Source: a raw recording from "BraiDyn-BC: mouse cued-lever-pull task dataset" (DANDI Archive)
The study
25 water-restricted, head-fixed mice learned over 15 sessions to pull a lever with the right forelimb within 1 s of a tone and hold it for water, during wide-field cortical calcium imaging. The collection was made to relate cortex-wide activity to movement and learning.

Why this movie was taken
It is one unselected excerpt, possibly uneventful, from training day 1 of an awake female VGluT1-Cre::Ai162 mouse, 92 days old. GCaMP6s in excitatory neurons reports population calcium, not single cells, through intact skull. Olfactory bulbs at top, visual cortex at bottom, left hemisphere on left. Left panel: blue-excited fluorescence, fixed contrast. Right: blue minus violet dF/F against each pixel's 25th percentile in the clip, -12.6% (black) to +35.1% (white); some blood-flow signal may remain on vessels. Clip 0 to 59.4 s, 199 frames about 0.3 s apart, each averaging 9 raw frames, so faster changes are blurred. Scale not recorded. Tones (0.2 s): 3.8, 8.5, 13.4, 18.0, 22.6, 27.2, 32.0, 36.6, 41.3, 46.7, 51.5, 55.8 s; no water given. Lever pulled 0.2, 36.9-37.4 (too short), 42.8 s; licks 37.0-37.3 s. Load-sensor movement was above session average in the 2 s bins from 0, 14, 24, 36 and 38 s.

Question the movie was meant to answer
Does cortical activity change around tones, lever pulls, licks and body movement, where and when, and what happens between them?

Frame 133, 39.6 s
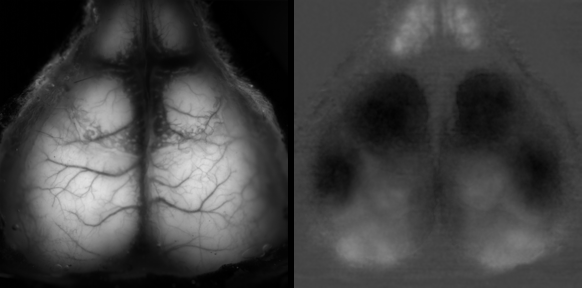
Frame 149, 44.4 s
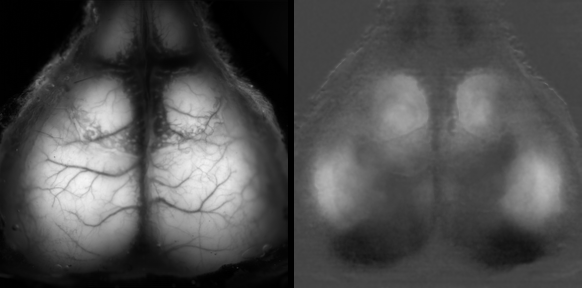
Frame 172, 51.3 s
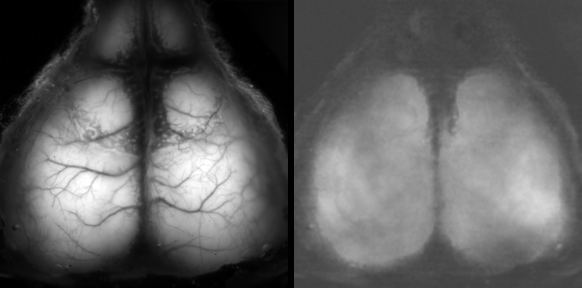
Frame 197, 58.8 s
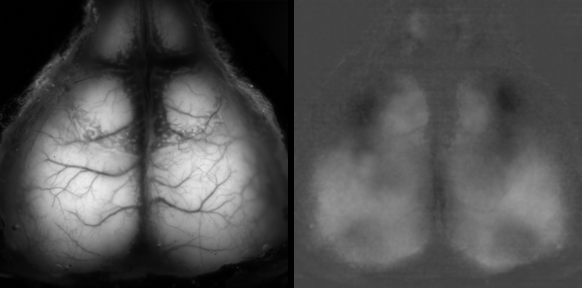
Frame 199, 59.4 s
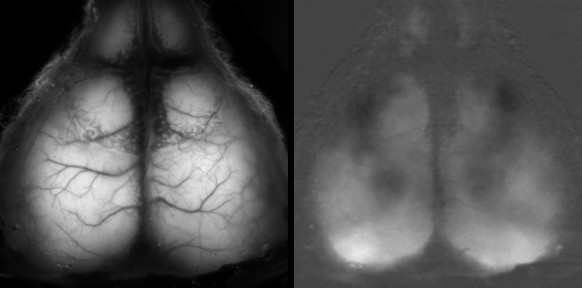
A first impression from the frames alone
Anterolateral frontal cortex slowly uncouples and falls silent while posterior cortex makes one of the clip's strongest and longest surges. Seen: at 54.3 and 55.8 s anterolateral frontal cortex lags while nearly all other cortex is strongly active. By 57.6 s it is a pair of deep, round low patches while visual and posterolateral cortex is near the top of the scale. The patches persist at 58.8-59.4 s after the posterior signal has faded. Medial frontal cortex is spared, unlike in movement bouts, where it falls. The notes date this silence to about 57 s, but its onset looks seconds earlier. Notes report the uncorrected signal falls as far, which favours reduced firing. Inference: frontal cortex has at least two compartments that can be shut down separately, perhaps orofacial/anterolateral motor cortex here, through local inhibition or loss of thalamic drive as vigilance or visual engagement changes. No pull, and no above-average movement bin, is logged.

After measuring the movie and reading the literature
Front-back cortical split in a still mouse
For about one second a motionless mouse's visual cortex was very active while a patch on each side of the front dipped; similar front-back patterns occur in the other recordings, but a dip this deep was seen once only.

Late in this clip a mouse that has barely moved for many seconds shows a striking picture: the back half of the cortex is bright and a round patch on each side of the front is dark. The dip is real. Anterolateral frontal signal falls from about +10% to -9% within 1.5 s while visual cortex is at its crest. Blue fluorescence alone shows the fall, and the image moves by at most a fifth of a pixel.

What does not hold comes next. A split of this depth was seen once: none of five other movies, from three mice in all, has an equal. A weaker form appears as single frames in two of five. The front does not detach slowly; it bounces about once a second and then drops abruptly for about a second. It is not silent, since it was lower at 17, 28 and 40 s. Medial frontal cortex is spared only relatively, and in blue alone it too lies below its mean; the ALF-medial gap is then no longer the clip's largest. The visual surge is the clip's strongest only after the violet subtraction; otherwise the one at 32.4 s is higher.

What kind of event is it? The clip's main front-back component, computed without the last 24 frames, already matches the event map (r -0.90), and frames with a similar front-half map occur in all five other movies (best r 0.82-0.96). Against this, whole-map matching is partly generic, and front-half first components match clearly in only two of five. Low-front, high-back frames are no more common than when one trace is slid in time, in six of six movies, and 16% of slides give a gap as large. So an extreme swing, with a frontal trough meeting a visual crest, is the simplest reading (about 70%). A low-vigilance state fits the flat load sensor and bulb signals, but is inference.

Cause and mechanism are untested. Nothing here can show inhibition, loss of thalamic drive, or an orofacial identity of the patch. One of twelve tones was followed by such a split. Small eye or face movements remain open because no video was available.

The source paper's passages and captions that I read do not discuss it. The nearest paper opened, PMC6510533, reports symmetric spontaneous fluctuations without obvious movement; PMC5883328 reports arousal effects of different sign across areas. What is left as new is one deep example of this pairing. A whole-session count against shifted data, with pupil and face video, would settle it.

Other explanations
1. Unseen small facial or eye movement: not tested, no video; load sensor and licks do not exclude it. About 12%.
2. Active shutdown of an anterolateral/orofacial compartment (local inhibition or lost thalamic drive): nothing here can test it. No excess coincidence with visual activity was found, and in blue alone the ALF-medial gap is not the clip extreme. The ALF-medial gap is never as large by shifted traces as expected of independent regions (observed -12.5; shift median -22.5), so the two are coupled more than separate. About 7%.
3. Tone response (tone at 55.8 s): in 1 of 12 tones ALF fell below -6% with visual above 20% 1.2-2.7 s later; the tone at 36.6 s, with pull, licks and movement, came near (-5.5 and 19.6%); the other 10 had gaps no deeper than -12.9%. About 6%.
4. Blood-flow residue or correction: cannot make the ALF fall (present in blue alone), but enlarges the visual crest and the apparent medial sparing. As a full explanation about 3%.
5. Motion, lighting, display, averaging: at most 0.22 px shift, opposite changes front and back, little clipping; about 2%.

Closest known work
Nearest opened: PMC6510533 (selected passages). Awake mice, widefield voltage and calcium; ongoing fluctuations without obvious body movement, largely symmetric between hemispheres and differing between areas. Same: spontaneous, bilateral, still animal. Left as new: only the particular pairing, anterolateral frontal low with visual high, seen once at this depth.
PMC5883328 (opened, selected passages): arousal changes differ in sign between cortical areas. Differs: voltage, aligned to running and pupil, no anterolateral frontal region.
PMC11116703 (opened, selected passages): group ICA in wake and anaesthesia separates regional components, less correlated when awake. Differs: no such pairing in the passages read.
PMC5328594 (opened, selected passages): cortical motifs, and thalamic spikes tied to cycles of cortical inhibition/excitation; bears on mechanism only.
PMC6608481 (Vanni & Murphy): could not be opened. PMC7869084: not opened, abstract opening only; fMRI anticorrelated networks in lightly anaesthetised mice.
Ten searches of the open collection; no paper found with this exact pattern, which is weak evidence of absence.

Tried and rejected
Blood flow as cause of the frontal fall. Displacement. Saturation. Slow uncoupling. More-than-chance coincidence of ALF low with visual high: no excess in 6 of 6 movies. Tone response: 1 of 12. My own first reading, that the pattern matches the leading component of every movie, was weakened: partly generic, and front-half matches are mixed.
Could the processing have produced it? Averaging nine frames could blur but not create opposite changes lasting four frames. The sign of the low depends on the excerpt's 25th percentile baseline, but the fall does not. The subtraction inflates the visual crest and medial sparing. The excerpt ends 1.5 s after the low, so recovery is only partly seen.
Limits: blue recovered from 8-bit values with an assumed camera offset of 1590; the regression correction was mine, on region traces; slopes came out negative (-0.02 to -0.63), so it is only a check; other mice aligned by midline and front/back limits, same mouse by vessels (r 0.95).

